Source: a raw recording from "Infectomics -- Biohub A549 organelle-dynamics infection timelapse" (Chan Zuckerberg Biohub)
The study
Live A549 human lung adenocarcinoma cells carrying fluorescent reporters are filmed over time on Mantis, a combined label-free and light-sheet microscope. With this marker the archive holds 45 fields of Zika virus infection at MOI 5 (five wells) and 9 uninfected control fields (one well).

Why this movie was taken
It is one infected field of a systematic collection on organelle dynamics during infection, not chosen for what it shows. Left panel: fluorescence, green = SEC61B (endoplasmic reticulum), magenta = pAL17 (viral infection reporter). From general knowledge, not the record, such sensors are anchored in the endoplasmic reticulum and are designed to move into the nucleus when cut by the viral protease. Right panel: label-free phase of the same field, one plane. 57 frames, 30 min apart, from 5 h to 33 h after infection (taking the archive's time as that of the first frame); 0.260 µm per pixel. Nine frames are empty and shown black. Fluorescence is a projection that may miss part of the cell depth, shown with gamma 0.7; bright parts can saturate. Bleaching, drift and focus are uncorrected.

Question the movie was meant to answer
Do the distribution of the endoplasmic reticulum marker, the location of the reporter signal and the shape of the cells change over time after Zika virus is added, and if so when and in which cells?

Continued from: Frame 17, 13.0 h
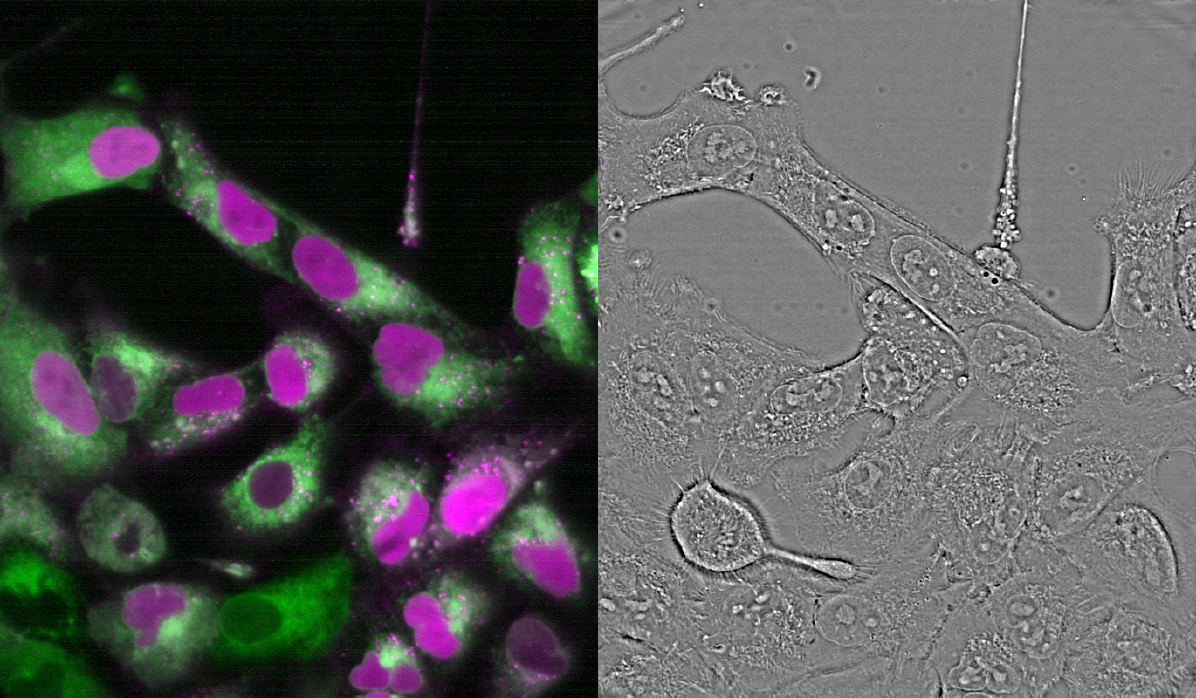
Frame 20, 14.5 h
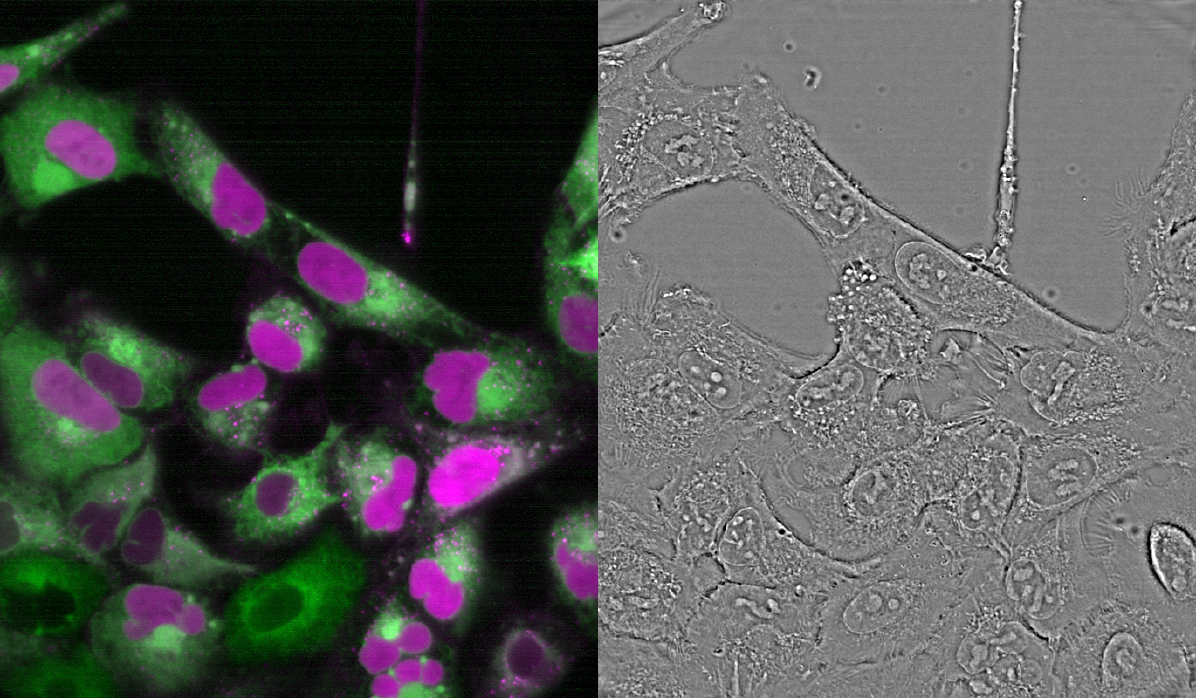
Several cells now gather ER beside the nucleus, after much of their pAL17 has already become nuclear. In the cell moving away from the elongated pair, SEC61B condenses stepwise from a diffuse field into a dense mass pressed into its notched nucleus. The pair's outer, ER-rich cell forms a compact SEC61B patch by 13.5 h and keeps it, about five hours after its nuclear pAL17 began to climb. At the lower edge, lobed nuclei surround similar dense spots, one present since about 9.5 h. Protease activity before membrane remodelling is the expected order for Zika, and other work finds ER compact beside the nucleus in some infected cells by 12 h and in most by 24 h (PMC8699624). ER crowding around the centrosome is compatible, since that structure forms next to it. The newcomer's nucleus stays near saturation.

The rounded cluster cell has divided, confirming mitosis: one daughter spreads along the former process by 13.5 h, the other flattens by 14.0 h, and both regain dim, pAL17-containing nuclei. Meanwhile neighbouring cells pull apart, opening a fibre-lined gap, while the small ER-rich cell extends SEC61B-filled arms toward it.

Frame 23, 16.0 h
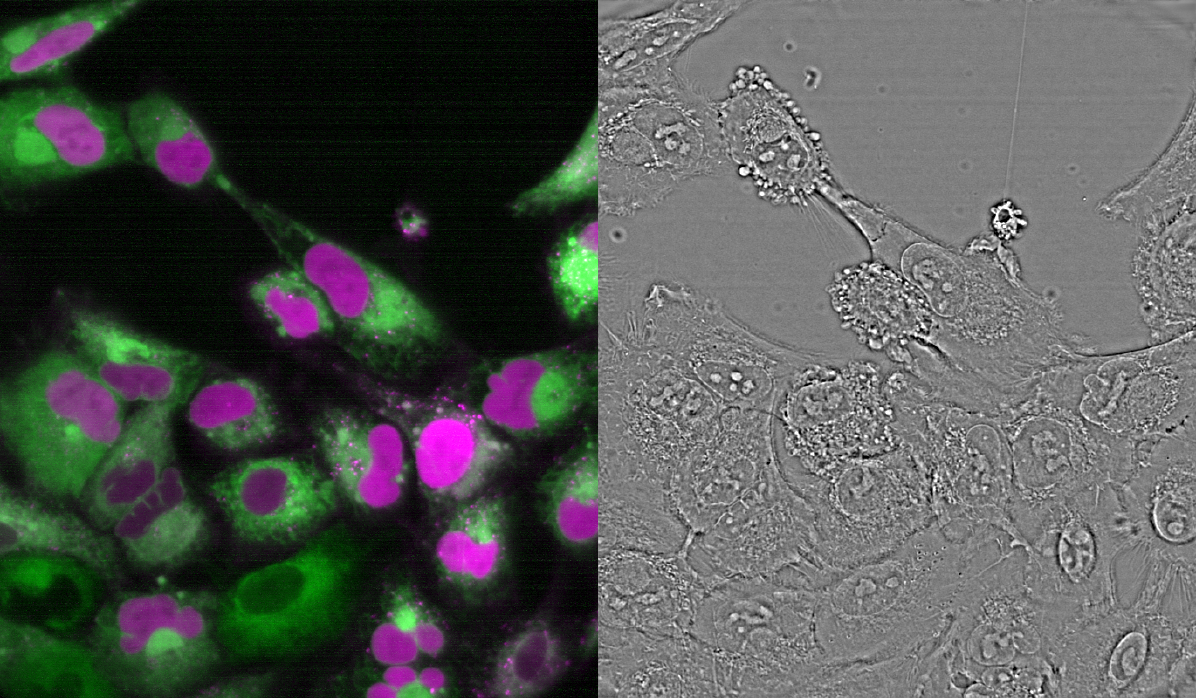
ER compaction is persisting and sharpening, which makes brief crowding during movement a weaker explanation. In the cell with the notched nucleus, SEC61B tightens into a rounder, better-bounded mass and the nucleus curves further around it. The pair's original outer cell, now at the left edge, and the lobed lower-edge nuclei keep their dense patches, and a cell entering behind the former shows another. Replication compartments fit better now, though SEC61B cannot identify viral membrane. Nuclear pAL17 does not rise in step because most reporter had already moved: little is left in the ER to release.

Contractility also rises. The once concave-edged cell, which had crept out along the pair, pulls away, leaving a SEC61B-lined strand, and blebs all over by 16.0 h; two central neighbours become rounded and blebbed from 15.0 h. Their nuclei retain pAL17, so envelopes are probably intact, and recovery or death will tell.

The newcomer, still near saturation, sends a pAL17-dotted process into the fibre-lined gap. The small ER-rich cell retracts its arms, and the spindle cell's tail collapses to a blebbed remnant on a fine thread.

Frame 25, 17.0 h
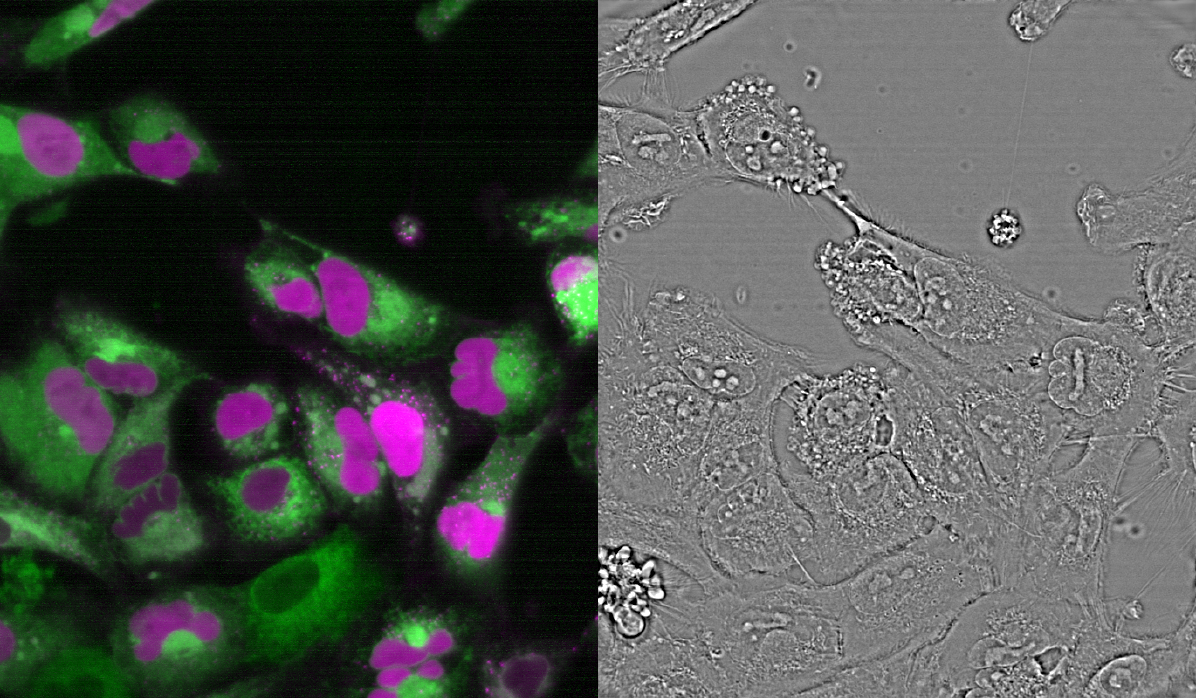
The first death-like collapse in this field now appears. The flat cell at the left edge, low in the cluster, rounds up by 16.5 h and becomes a mass of coarse blebs by 17.0 h, its SEC61B broken into clumps. Apoptosis is likely. Its nucleus was poor in pAL17 beforehand, but its low reporter expression means that says little about infection.

Nuclei continue to deform around gathered ER. In the notched cell beside the newcomer, the nucleus becomes many-lobed while the SEC61B mass persists but looks broader and more granular rather than tighter. The once concave-edged cell, now outermost along the pair, also acquires a deeply notched nucleus. Replication-compartment growth could push in the envelope, but cytoskeletal tension could fold it too.

Below the newcomer, a compact cell extends a broad ER-filled arm. Its nuclear pAL17 stays strong despite the spreading, making it another candidate, though high expression could explain this. The newcomer remains near saturation.

ER withdraws from that outermost cell's strand. The blebbing central cells persist without collapsing, so contraction there is not yet death.

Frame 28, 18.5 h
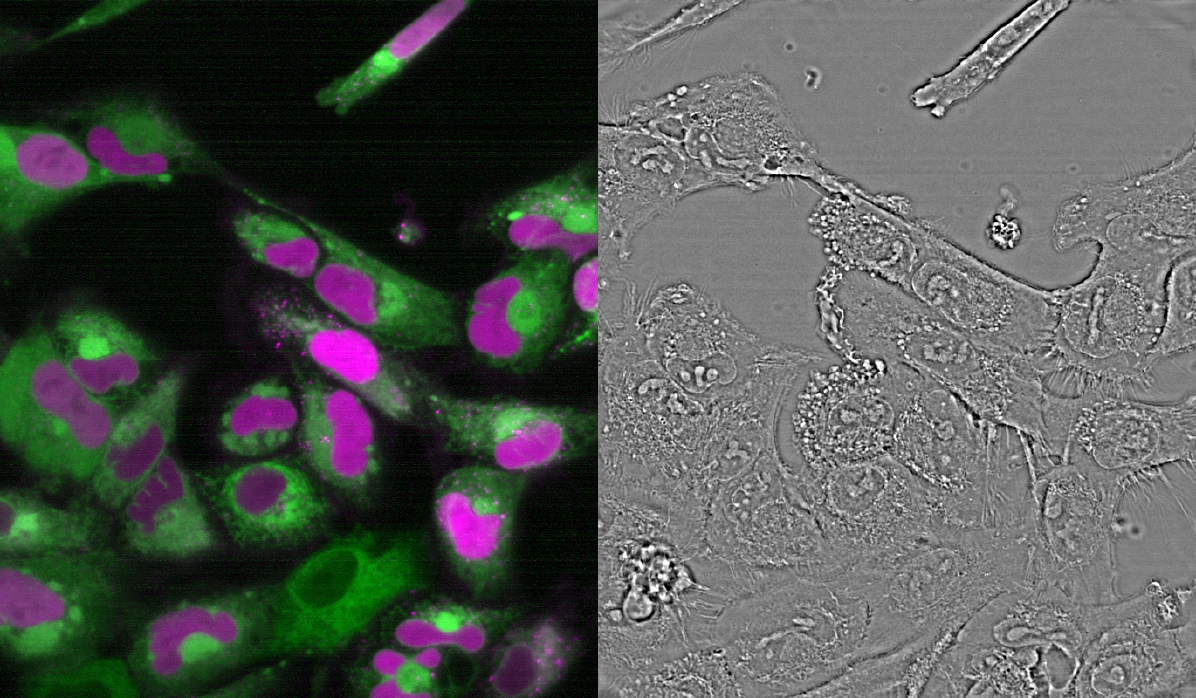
The ER keeps gathering into rounded juxtanuclear masses, and nuclei fold around them. In the notched cell near the newcomer, SEC61B condenses into a sharply bounded ball by 18.0 h while its many-lobed nucleus becomes a thick crescent, so the earlier broadening was temporary. A compact patch also sharpens in the left cluster, and the nucleus of the once concave-edged cell curls around a rounder ER zone even as that cell loses its blebs and respreads, so contraction alone is a poor explanation. In other work, Zika gathers most ER into one compartment beside the centrosome and makes the nucleus concave (PMC8699624). The flat ER-rich cell keeps diffuse ER, so the change is cell-specific; it has no detectable pAL17, so its dark nucleus says nothing about protease.

Nuclear pAL17 no longer rises because the reporter is already mostly nuclear. The newcomer stays near saturation as it slides toward the pair; the candidate below retracts its arm.

The collapsed cell remains blebbed without recovering, supporting death. A narrow rod-shaped cell with a dense ER patch enters; it could be the spindle cell, but that cannot be traced.

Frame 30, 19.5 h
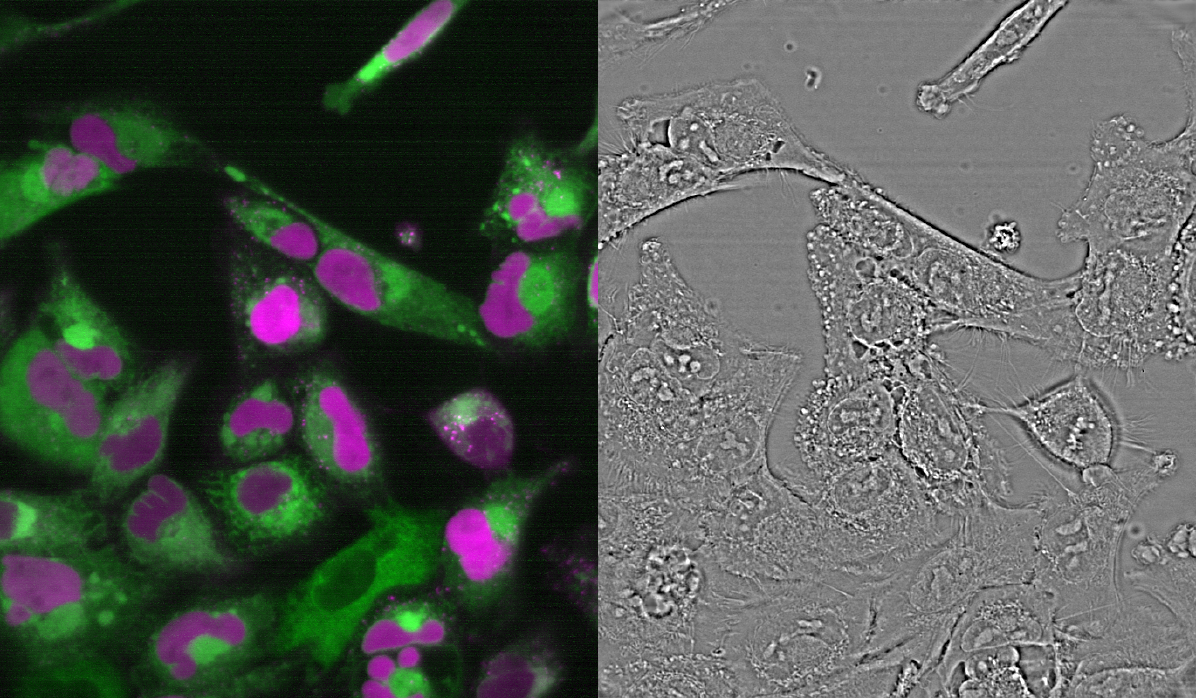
A right-side cell suddenly releases its nuclear pAL17 into the cytoplasm because it is entering mitosis and its nuclear envelope has opened. Its nucleus is bright at 18.5 h; by 19.0 h it has dimmed while reporter fills the still-spread cell to its thin margins, and by 19.5 h the cell has contracted onto retraction fibres. A bar now crosses its centre in the label-free image, as expected of chromosomes aligned at metaphase, which argues against rupture of a stressed nucleus. The SEC61B patch stays to one side rather than ringing the centre, so gathered ER seems to survive into mitosis. The reporter that reaches the thin margins must be soluble, so much of it was already free of the ER; its loss from the nucleus does not mean the protease stopped.

Elsewhere, ER masses persist in the folded nuclei. In the pAL17-rich candidate below, SEC61B condenses further into the nuclear notch as a thin process extends, strengthening the case for infection remodelling without proving it. The upper-right cell's nucleus becomes more lobed beside gathered ER. The newcomer draws its still near-saturated nucleus toward the elongated pair, while the flat ER-rich cell keeps diffuse ER despite changing shape.

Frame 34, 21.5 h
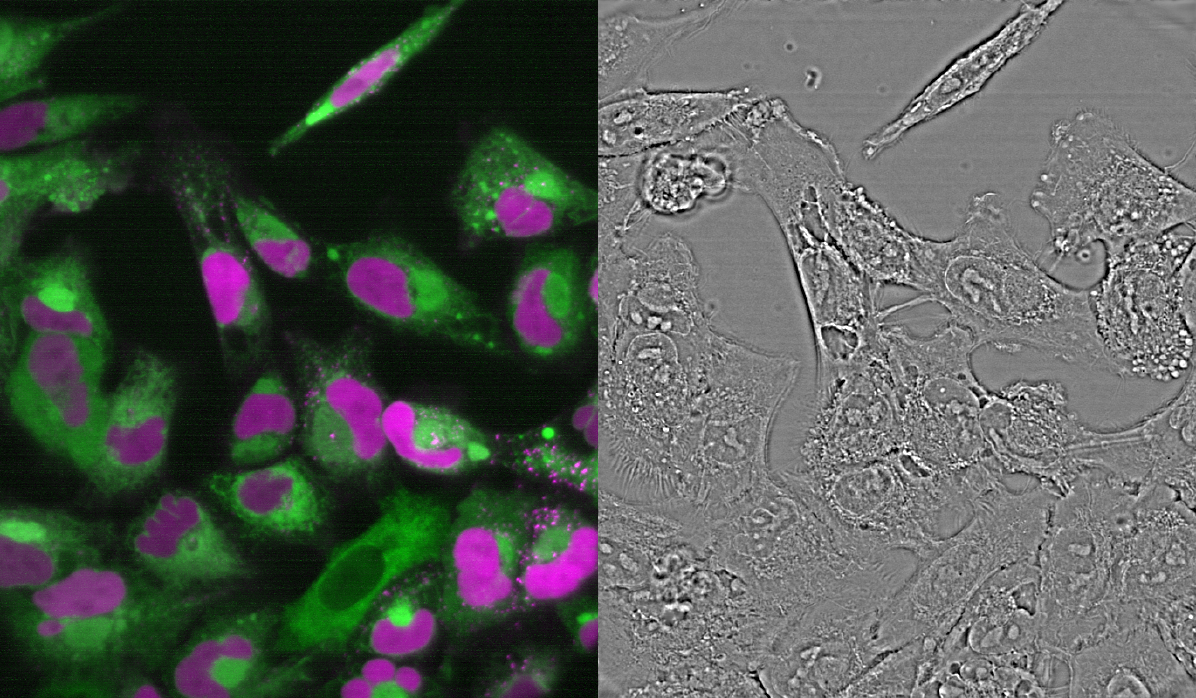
The right-side cell completes its division. By 20.0 h two reporter-filled bodies lie side by side, and by 20.5 h each shows a nucleus regaining pAL17, as after envelope reassembly. One daughter blebs, then respreads; by 21.0 h its bright nucleus is already a crescent around gathered SEC61B and a pAL17 spot. The ER organization that bends nuclei can therefore be present or re-established within about an hour of division. Rapid refilling fits a soluble pool that is already cut.

A second death-like collapse strikes the pair's original outer cell, the ER-rich one whose nuclear pAL17 rose first and whose ER patch formed at 13.5 h. Its nucleus is smaller and mottled at 19.5 h; by 20.0 h it is a blebbed ball with clumped SEC61B and a pAL17-filled bleb, and it does not recover. Apoptosis is likely, though an infection cause is unproven.

ER masses persist elsewhere, and the central cell's becomes rounder in its nuclear hollow. The near-saturated newcomer stretches toward the once concave-edged cell as the strand there breaks. Another pAL17-rich cell enters with the same crescent arrangement but no baseline, while the flat ER-rich cell remains unchanged.

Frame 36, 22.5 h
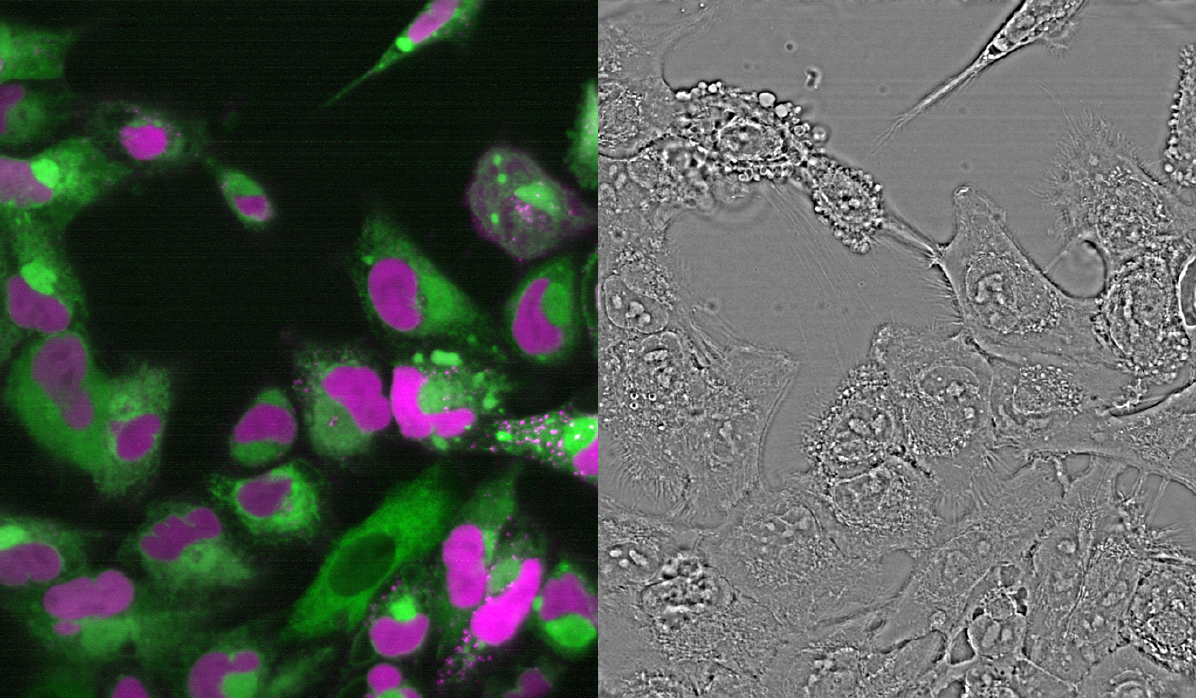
The newcomer and its smaller partner lose their hold on the cluster and recoil. Still stretched at 22.0 h, by 22.5 h both are short, blebbing bodies beyond an open gap crossed by retraction fibres, so stored contractile tension probably pulled them back. Their nuclei keep pAL17, so this is not yet death.

The upper-right cell releases nuclear pAL17: its nucleus dims by 22.0 h, and reporter spreads to the cell margins by 22.5 h while SEC61B bodies persist. Mitotic entry is likely after the similar division at 19.5 h, but the cell stays fairly spread, so envelope rupture remains possible.

In the central crescent-nucleus cell, a daughter of that division, bright SEC61B bodies multiply around a paler juxtanuclear mass, perhaps as stacked or fragmented ER. The flat ER-rich cell remains diffuse.

The cell that collapsed at 20.0 h does not respread. Its ball persists, out of focus as though lifted off the surface, while a different spread cell with an intact nucleus and dense ER patch moves in beneath it from the left edge.

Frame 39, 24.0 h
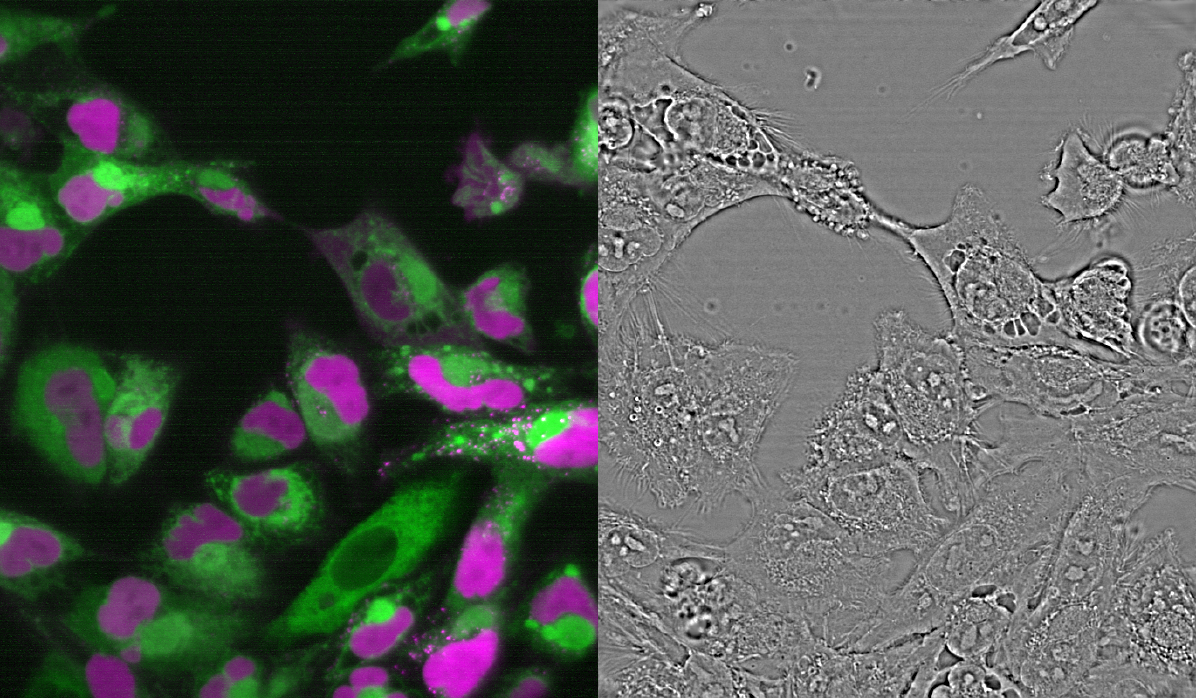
The upper-right cell is probably completing division, supporting mitosis rather than rupture. It rounds onto retraction fibres by 23.0 h, is nearly spherical by 23.5 h, and by 24.0 h gives way to two adjoining bodies. They look unequal, without clear pAL17-filled nuclei, so aberrant division or death is not excluded.

The inner cell of the original elongated pair differs: between 23.5 and 24.0 h its nucleus loses over half of its pAL17 while reporter fills the cytoplasm, yet the nucleus stays outlined, the cell stays spread and vacuoles, first small at 23.5 h, open in its cytoplasm. The envelope has probably become leaky, although early mitosis could look similar. In other work, Zika causes ER-derived vacuolation and paraptosis-like death (PMC7508361). Vacuoles also surround the larger recoiled cell's nucleus, but it keeps its pAL17, loses blebs and respreads.

The crescent-nucleus cell's bright SEC61B bodies become smaller while its pale juxtanuclear mass persists, so those bodies are dynamic. The flat ER-rich cell still has diffuse ER; it carries no detectable pAL17, so its dark nucleus cannot be read.

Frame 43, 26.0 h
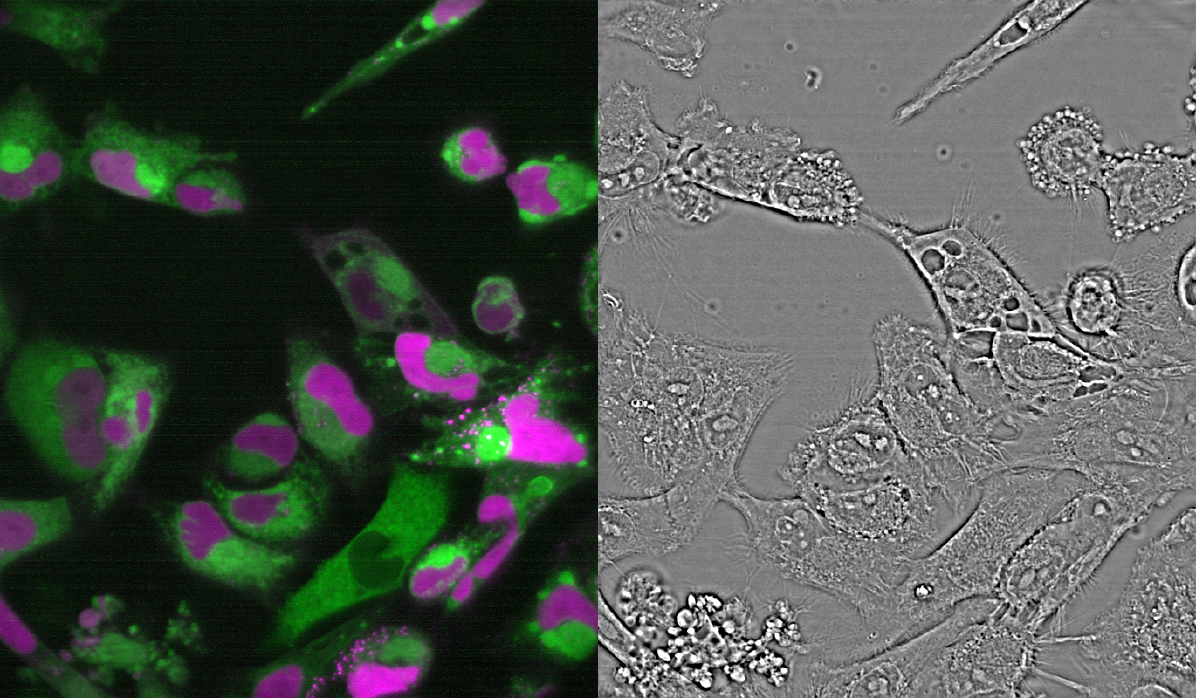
Cells are now failing in at least two ways. The leaky-nucleus cell keeps vacuolating: its vacuoles enlarge, probably by fusion, nuclear pAL17 falls to about the cytoplasmic level by 25.5 to 26.0 h, and the nuclear outline blurs in fluorescence. A nucleolus remains visible and the cell stays spread, which makes full mitosis unlikely. Paraptosis-like death would begin this way, but the cell has not collapsed and recovery is open. Its smaller crescent-nucleus neighbour, the cell whose ER had formed a sharp ball at 18 h, collapses abruptly by 24.5 h to a SEC61B-rimmed remnant with dim pAL17; soluble reporter probably escaped through a permeable membrane. In the lower left, a flat cell still intact at 25.0 h is fragmented into SEC61B-containing blebs by 25.5 h, as in apoptosis.

The upper-right daughters have pAL17-filled nuclei by 24.5 h, so that division succeeded, although both then bleb.

The SEC61B mass rounds into a compact ball in the brightest pAL17 cell, which has no baseline. By 26.0 h the flat ER-rich cell's nucleus is notched, with ER in the hollow: remodelling, movement or preparation for division could each deform it, and without reporter it gives no protease reading.

